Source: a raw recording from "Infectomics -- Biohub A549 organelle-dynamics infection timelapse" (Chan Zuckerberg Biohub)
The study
Live A549 human lung adenocarcinoma cells carrying fluorescent reporters are imaged in 3D over time on Mantis, a combined label-free and light-sheet microscope. Three conditions were filmed with this marker, 81 fields each: uninfected (well B2), dengue virus at MOI 5 (B3) and Zika virus at MOI 5 (B4).

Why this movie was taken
It is one field of the dengue well, from a collection recording cell and organelle dynamics during infection; it was not chosen for what it shows. Left panel: fluorescence, green = CAAX-mScarlet (plasma membrane), magenta = H2B-IFP (nucleus). Right panel: label-free phase of the same field, one plane. There are 11 frames, 120 min apart, from 5 h to 25 h after infection (taking the archive's "hours post perturbation" as the first frame); 0.260 µm per pixel. No channel reports which cells are infected. The fluorescence is a projection that may not span the cells' whole depth, shown at gamma 0.7 with fixed contrast; the brightest parts can saturate. Bleaching, drift and focus are uncorrected. Fields of one well can overlap, so they are not independent replicates.

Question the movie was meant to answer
How, if at all, do the shape, membrane, nuclei and number of cells in a dengue-exposed well change between 5 and 25 h, and would the same be seen in uninfected cells?

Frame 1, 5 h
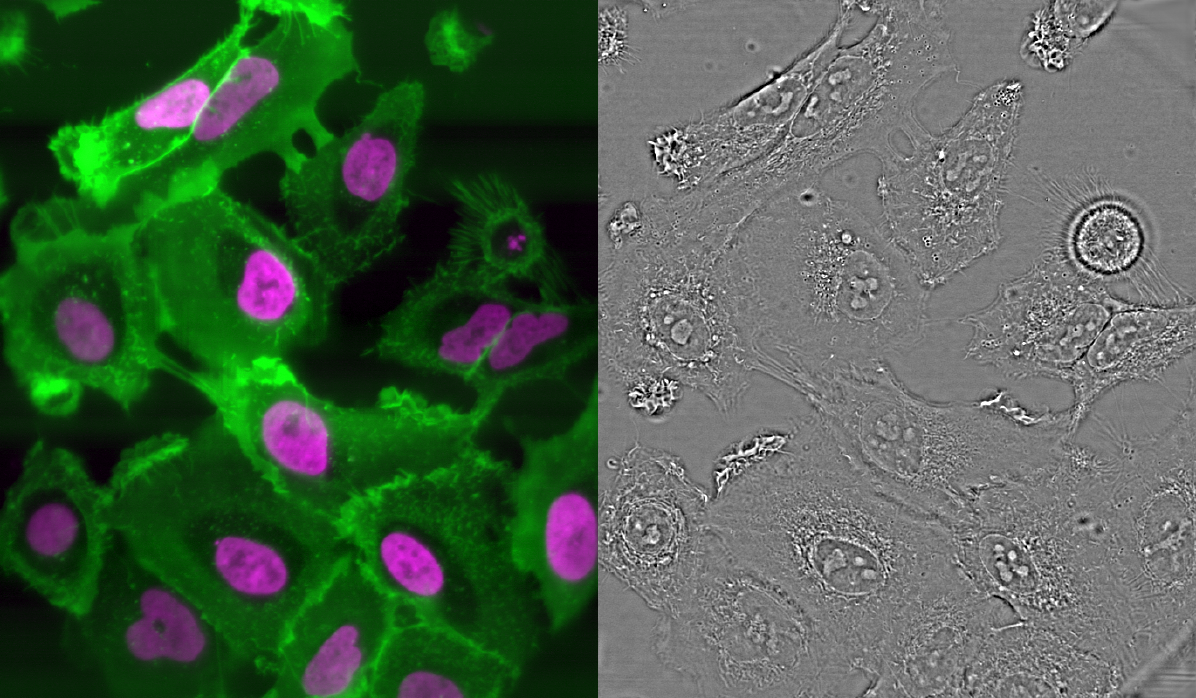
These are A549 lung epithelial cells, growing flat as a loose sheet with open spaces into which they can migrate and divide. The CAAX tag anchors mScarlet in the plasma membrane's inner face, outlining ruffles, filopodia and cell contacts, while H2B-IFP marks chromatin. In other work, dengue virus enters by endocytosis, releases its RNA from endosomes and replicates on remodelled ER membranes, with new virions usually leaving after about half a day or more. The experiment asks whether that burden alters cell shape, membrane, nuclei or survival; neither marker reports the virus itself.

At 5 h most cells look healthy and in interphase: they are well spread, with smooth oval nuclei whose H2B-poor gaps match the nucleoli seen in phase. Membrane folds into dense ruffles at several free edges, and neighbours share tight borders or thin bridges. The small CAAX puncta around nuclei are probably endosomal or Golgi membrane. One cell has rounded up on a halo of retraction fibres, which suggests mitosis; its small H2B patches may mean the projection misses most of its chromatin, though early death is possible. One nucleus is deeply lobed, which is not unusual in this cancer line. Nothing here distinguishes infected from uninfected cells.

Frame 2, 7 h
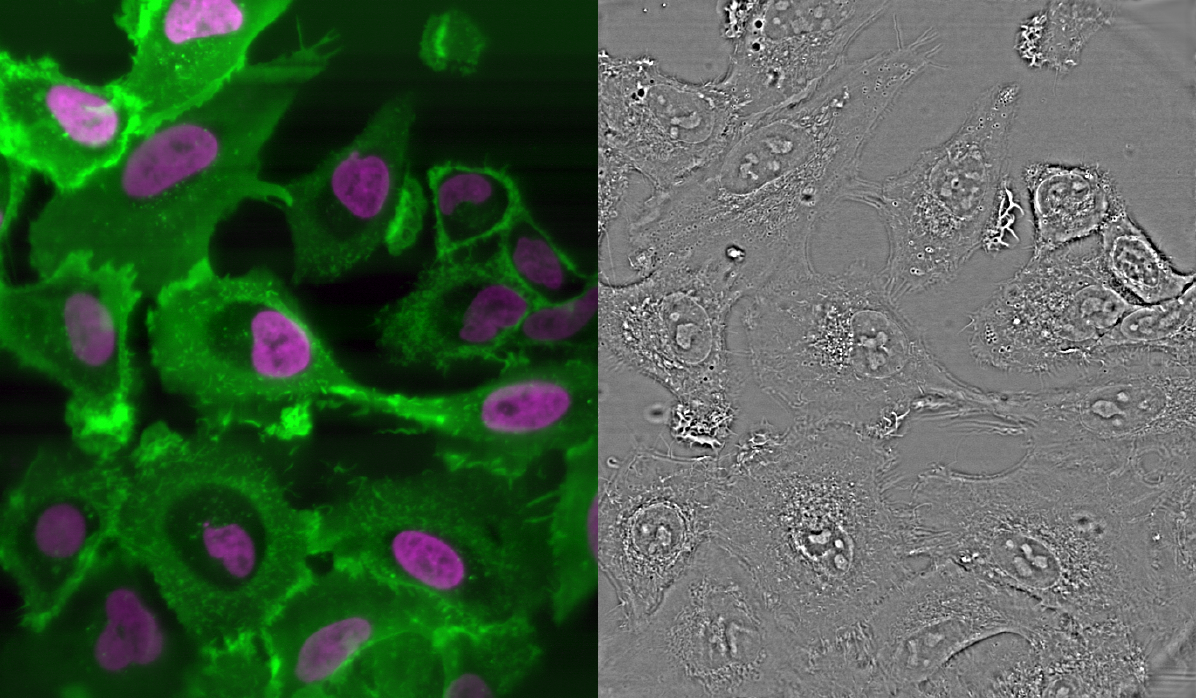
The rounded cell completed mitosis: two small cells with separate, rather even H2B-marked nuclei now occupy its place. This supports the earlier mitotic reading over early death and suggests that the projection had missed much of its chromatin. The daughters remain compact, with strong CAAX outlines and high phase contrast, probably because they have not fully respread and rebuilt their adhesions.

Elsewhere the sheet is rearranging by migration. The two cells sharing a tight border at the top have separated, and the dimmer one has spread into the space below. Of the two central cells, the lower appears to have carried its nucleus about 60 µm away, leaving a taut process stretched back toward its partner, which moved only about 16 µm; with only two time points, this identity is probable. Such motility implies active actin and adhesion turnover.

One lower nucleus looks smaller and indented, perhaps from deformation or incomplete projection, while its cell stays spread. Division and migration are normal A549 behaviour, so at 7 h nothing points specifically to dengue.

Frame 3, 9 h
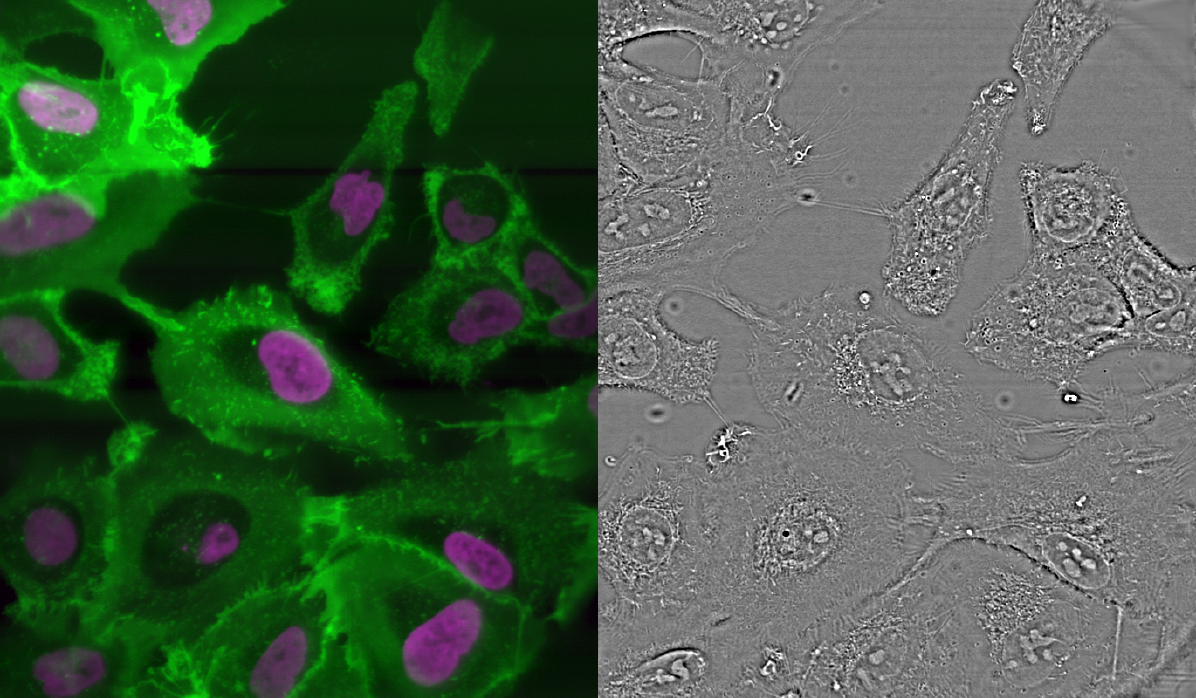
The cells keep remodelling their contacts by migrating, and the gaps in the sheet widen. The large dim cell near the top withdraws from both neighbours, leaving a thin membrane tether to one and a narrow process reaching the central cell, as happens when cell bodies retract faster than adhesions release. The tethered cell narrows into a migratory shape with a ruffled end, and its rounded nucleus becomes strongly lobed. Cytoskeletal forces probably deform it; the H2B stays coarse rather than collapsing into dense fragments, so apoptosis is unlikely. The central cell's long bridge is gone, its former partner has apparently moved toward the field edge, and another cell moves in from below.

The daughters look less compact, consistent with respreading. One shows only an H2B crescent where phase shows a whole round nucleus, so the projection can truncate nuclei; the small lower nucleus may be another case.

No death is visible, and nucleus counts here change by migration. Nothing requires dengue to explain it.

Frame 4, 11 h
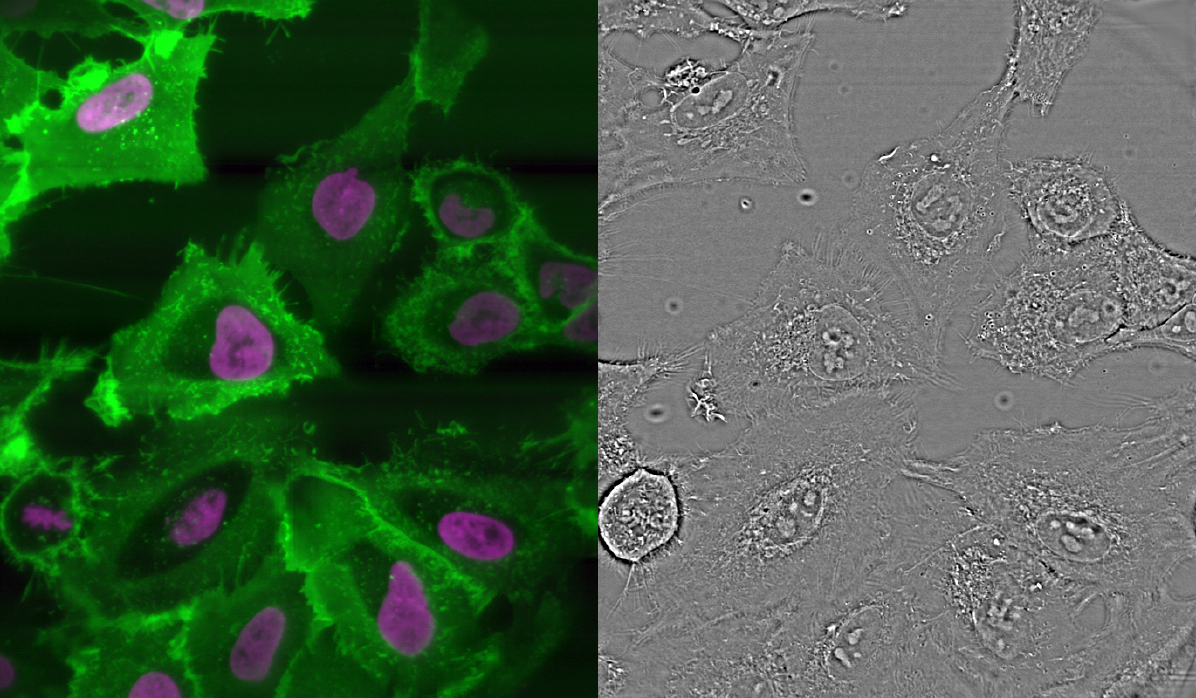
A second cell has entered mitosis: the flat interphase cell at the lower left has rounded up on retraction fibres, and its H2B is gathered into a slightly ragged bar, which suggests late prometaphase or metaphase. Spindle microtubules are probably aligning its chromosomes while cortical actomyosin tension rounds it. At least this cell still progresses through the cycle, although its infection status is unknown.

The formerly lobed nucleus is now nearly round with one small protrusion, as its narrow cell flattens and touches its upper neighbour. This reversal supports mechanical deformation over apoptosis. The central cell draws in its long tail and becomes triangular, with many short membrane folds or protrusions and a ruffled corner. The large dim cell has apparently migrated out of the field, while the bright cell above spreads a broad sheet into part of the space.

The small lower H2B patch and the daughter's crescent still sit within larger nuclei in phase, supporting truncation. No death is visible, and nothing here is specific to dengue.

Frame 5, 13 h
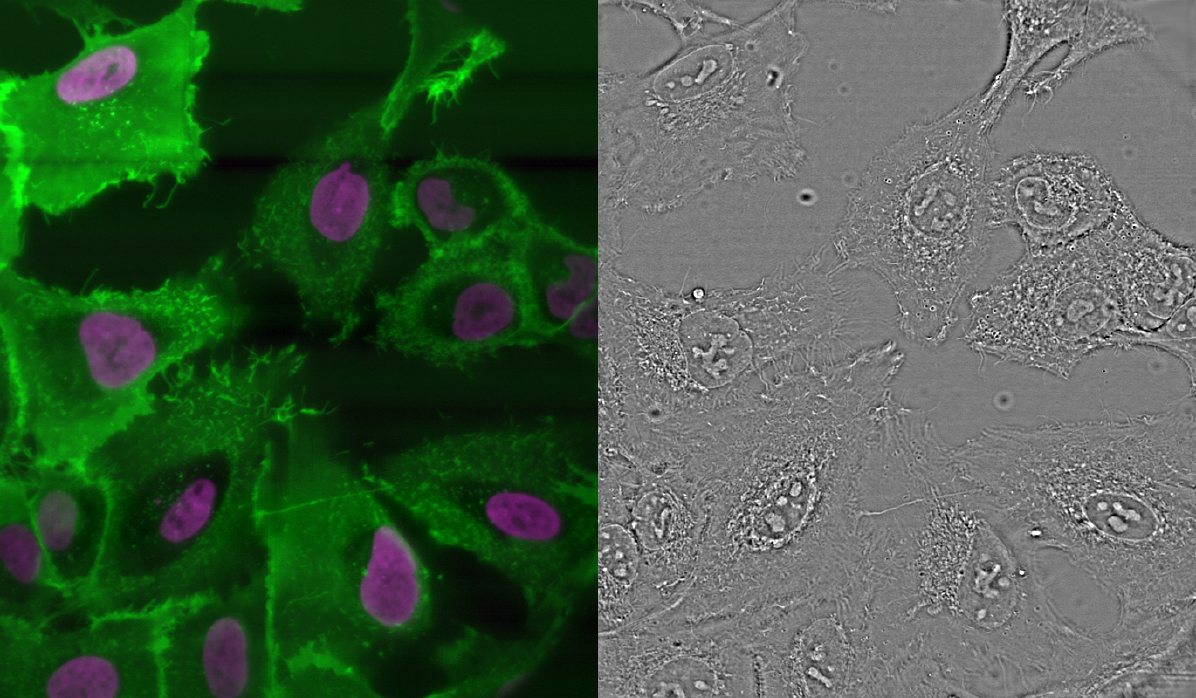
The second mitosis has apparently finished. Where the rounded cell stood, two adjacent cells share a thin CAAX-lined border, which supports the metaphase reading. Each has a smooth, evenly H2B-marked nucleus, and phase already shows nucleoli, so chromatin has decondensed and nuclear envelopes have probably re-formed. The cells have flattened again, so at least this cell could both divide and re-adhere.

The central cell has probably migrated about 32 µm toward its former ruffled corner, closing much of the gap there and contacting its neighbours. Actin-driven protrusion probably pulls it along. The large flat cell beneath it pushes a sheet with branching membrane folds and filopodia into the vacated space. The cell to its right also spreads, losing its folded edge, while a gap opens behind it.

A tiny H2B spot beside the flat cell's nucleus persists, already separate from the nucleus at 9 h; it may be a micronucleus. No death is visible, and nothing points specifically to dengue.

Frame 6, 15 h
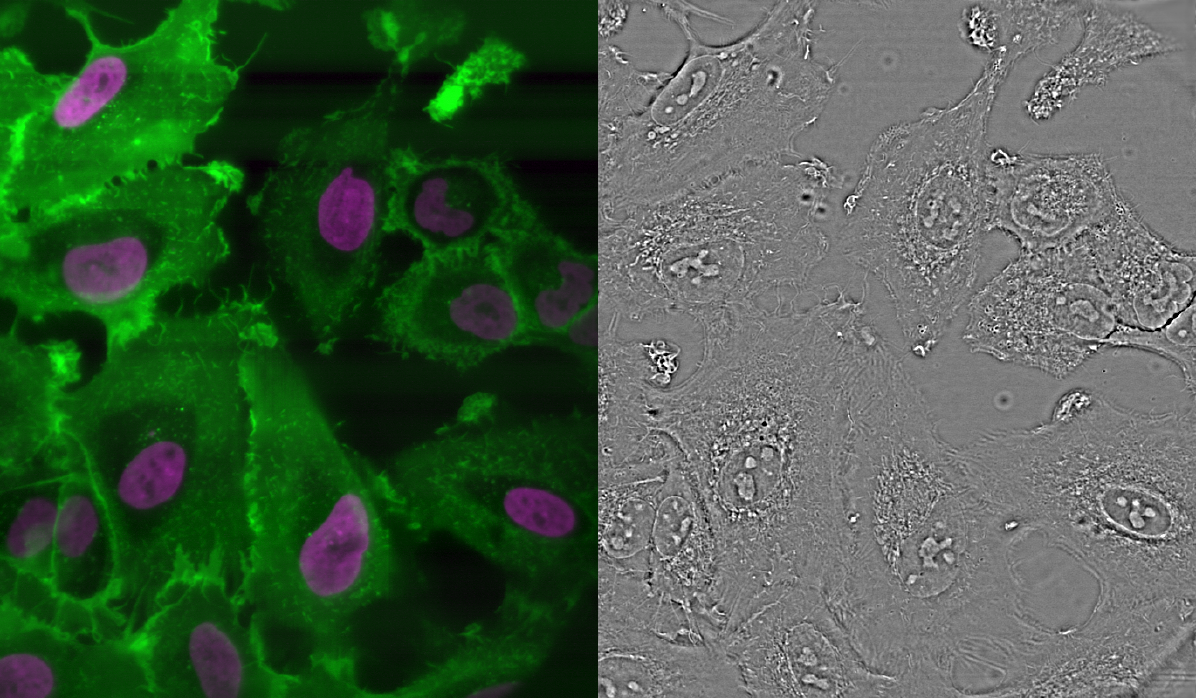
The sheet is closing one gap by migration and opening another. The large cell at the left edge moves its nucleus roughly 21 µm toward the bright cell above, and both spread until they meet. Their new border is a toothed CAAX seam with small round holes, as when interdigitating protrusions touch first and contacts then zip up, probably through cadherins. Behind the migrating cell a rounded gap opens, while the flat cell below follows, trading its fringe of branching folds for a smoother sheet and finer filopodia.

Several cells now carry compact, phase-dense ruffles at free edges or tips, probably protrusions folding back where adhesion failed. The elongated cell's link to the cell above thins to a beaded process but still reaches it; beside that link, another protrusion from the upper edge ends in a dense, free ruffled tip. Ruffling was present at 5 h, so this increase is not evidence of infection without uninfected controls.

The second division's daughters stay flat and paired. The possible micronucleus persists; no cell visibly dies.

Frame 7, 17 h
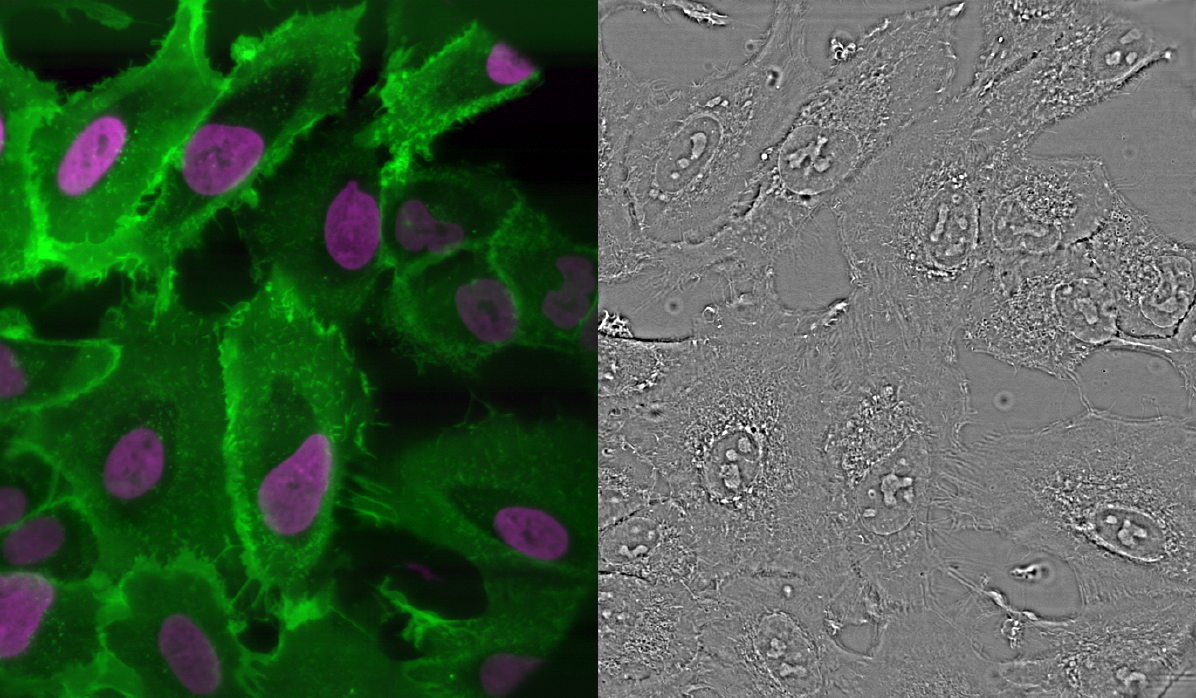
The sheet is knitting together by migration, and contacts rearrange without being lost. The left-edge cell has apparently slid past its bright neighbour, carrying its nucleus about 42 µm and stretching into a narrow shape, while the bright cell moves about 16 µm the other way. Part of their border still has small holes, so the contact probably remodels as they slide instead of zipping shut uniformly.

The formerly narrow cell broadens and meets neighbours on several sides; its nuclear protrusion persists. The cell with the dense free tip advances from the upper edge, its nucleus now in view, and its ruffled front reaches the sheet. The central lower cell advances about 19 µm, spreading a ruffled front and trailing straight retraction fibres.

The possible micronucleus is no longer resolved apart from its nucleus; a small bump on the nuclear edge may be the same body. A phase-dense fragment with faint H2B lies in the lower gap; it could be debris from a dead cell, but no cell is seen dying. This vigorous motility does not indicate infection status.

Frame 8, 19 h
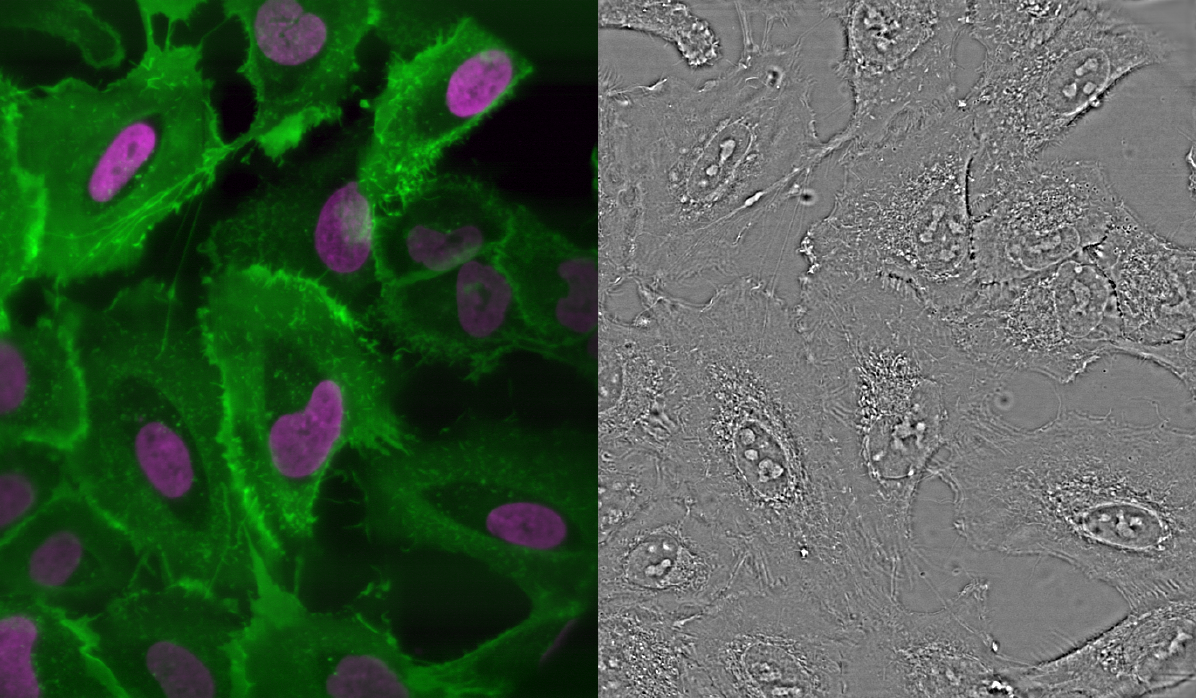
The contact that had been remodelling at the upper left now largely gives way. The sliding cell has apparently kept migrating, carrying its nucleus about 37 µm upward, where it appears indented. It remains joined to its bright neighbour by a narrow CAAX-lined tether. Taut membrane folds in the bright cell converge on that point, and two long threads run down to the flat cell below, as when adhesions hold while actomyosin pulls cell bodies apart.

The central lower cell closes the space ahead by spreading a broad, fringed front toward the cell with the nuclear protrusion. Its own nucleus advances about 14 µm and becomes kidney-shaped, probably from mechanical deformation. The upper-right cell's CAAX-rich edge now overlaps that protruding nucleus in projection, suggesting one cell is partly crawling over another.

The flat cell's possible micronucleus is again seen as a separate H2B spot beside a smooth oval nucleus, so it had not been lost at 17 h. The fragment in the lower gap is gone, consistent with loose debris. No death or mitosis is visible, and nothing identifies infection.

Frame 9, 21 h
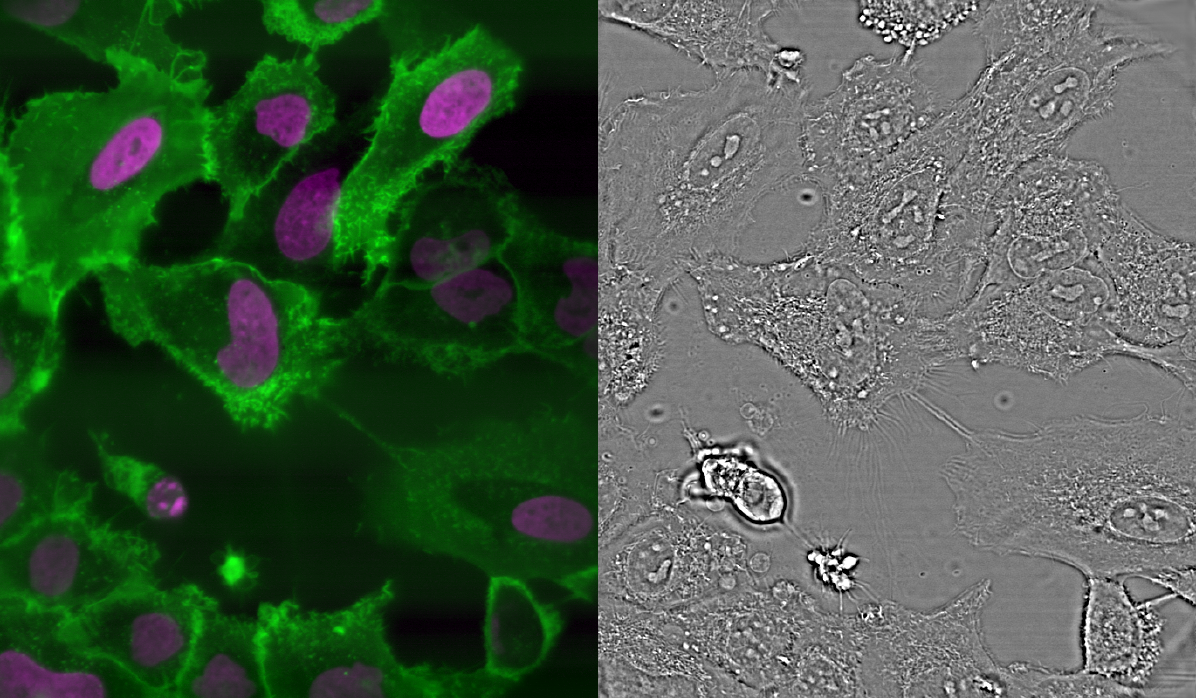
The first likely death appears, probably by apoptosis. The large flat cell left of centre, the one with the possible micronucleus, still had a smooth oval nucleus at 19 h but is gone; in its place lies a shrunken, strongly refractile body whose nucleus is only about 11 µm across, with H2B in bright clumps. Caspases probably dismantled its cytoskeleton and condensed its chromatin. The small irregular body and clumps inside a round nucleus argue against mitosis. A nearby CAAX-rich, H2B-free cluster of blebs is probably a fragment of this cell.

The central cell has withdrawn upward, carrying its still-indented nucleus about 29 µm and leaving retraction fibres behind. Whether losing its neighbour triggered this is unknown. Together, the collapse and retreat open a large gap. Above, a cell has apparently moved down from the top, and a heavily beaded cell at the edge may be blebbing.

Dengue could kill a cell by now, but A549 cells infected at the same MOI showed little death at 28 h in other work [PMC3966871]. Chromosome missegregation, spontaneous death or light damage could look the same.

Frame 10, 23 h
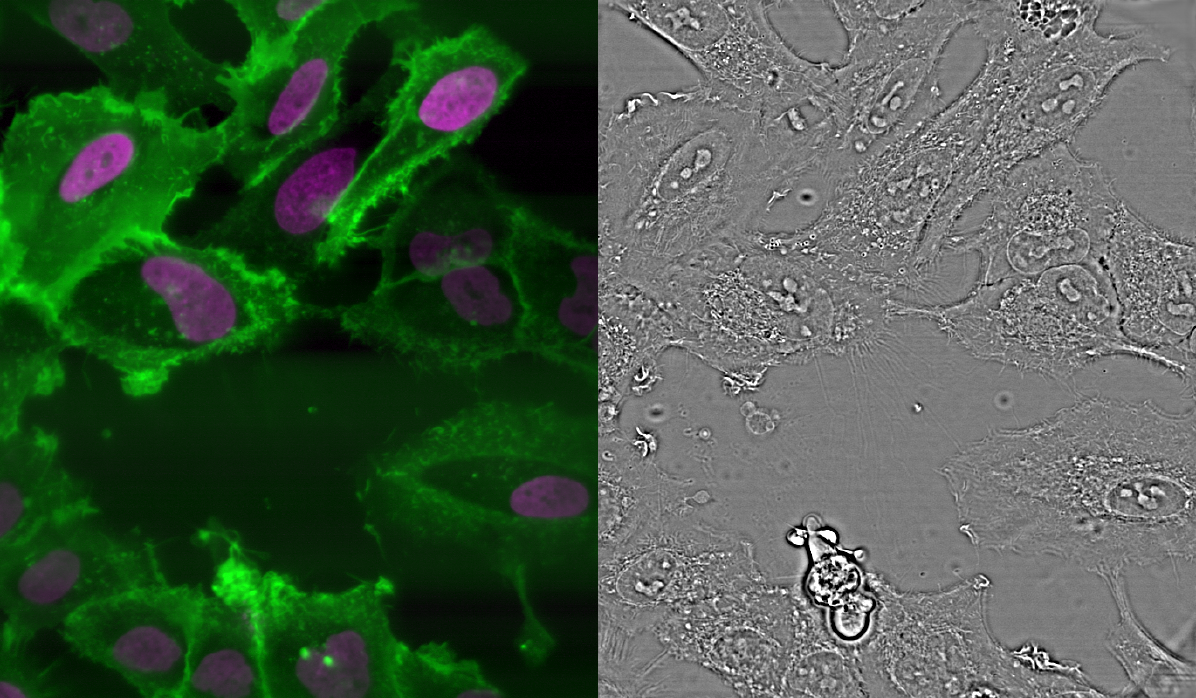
The dying cell has broken up further and lost its place on the substrate. Its shrunken body no longer lies in the gap, and a cluster of refractile, CAAX-rich blebs now sits against the lower cells, where only the smaller fragment lay before. A thread linked the two at 21 h, so the body was probably pulled or drifted onto the fragment, supporting a common origin. Its chromatin has come along: a small group of H2B-bright granules, fainter than the clumps at 21 h, lies inside the lower refractile lobe, as expected when a condensed nucleus fragments. CAAX puncta over a nearby nucleus could be engulfed debris or ordinary endosomes.

Survivors do not yet fill the gap. The central cell instead moves its nucleus about 18 µm toward the bright cell, joining it along a toothed seam and leaving a dense ruffle behind. The narrow lower-right cell has apparently left the field, with only a thin process remaining there. The possibly blebbing edge cell cannot be followed reliably.

No second death is clear, and most nuclei stay smooth, so one death cannot be attributed to dengue.

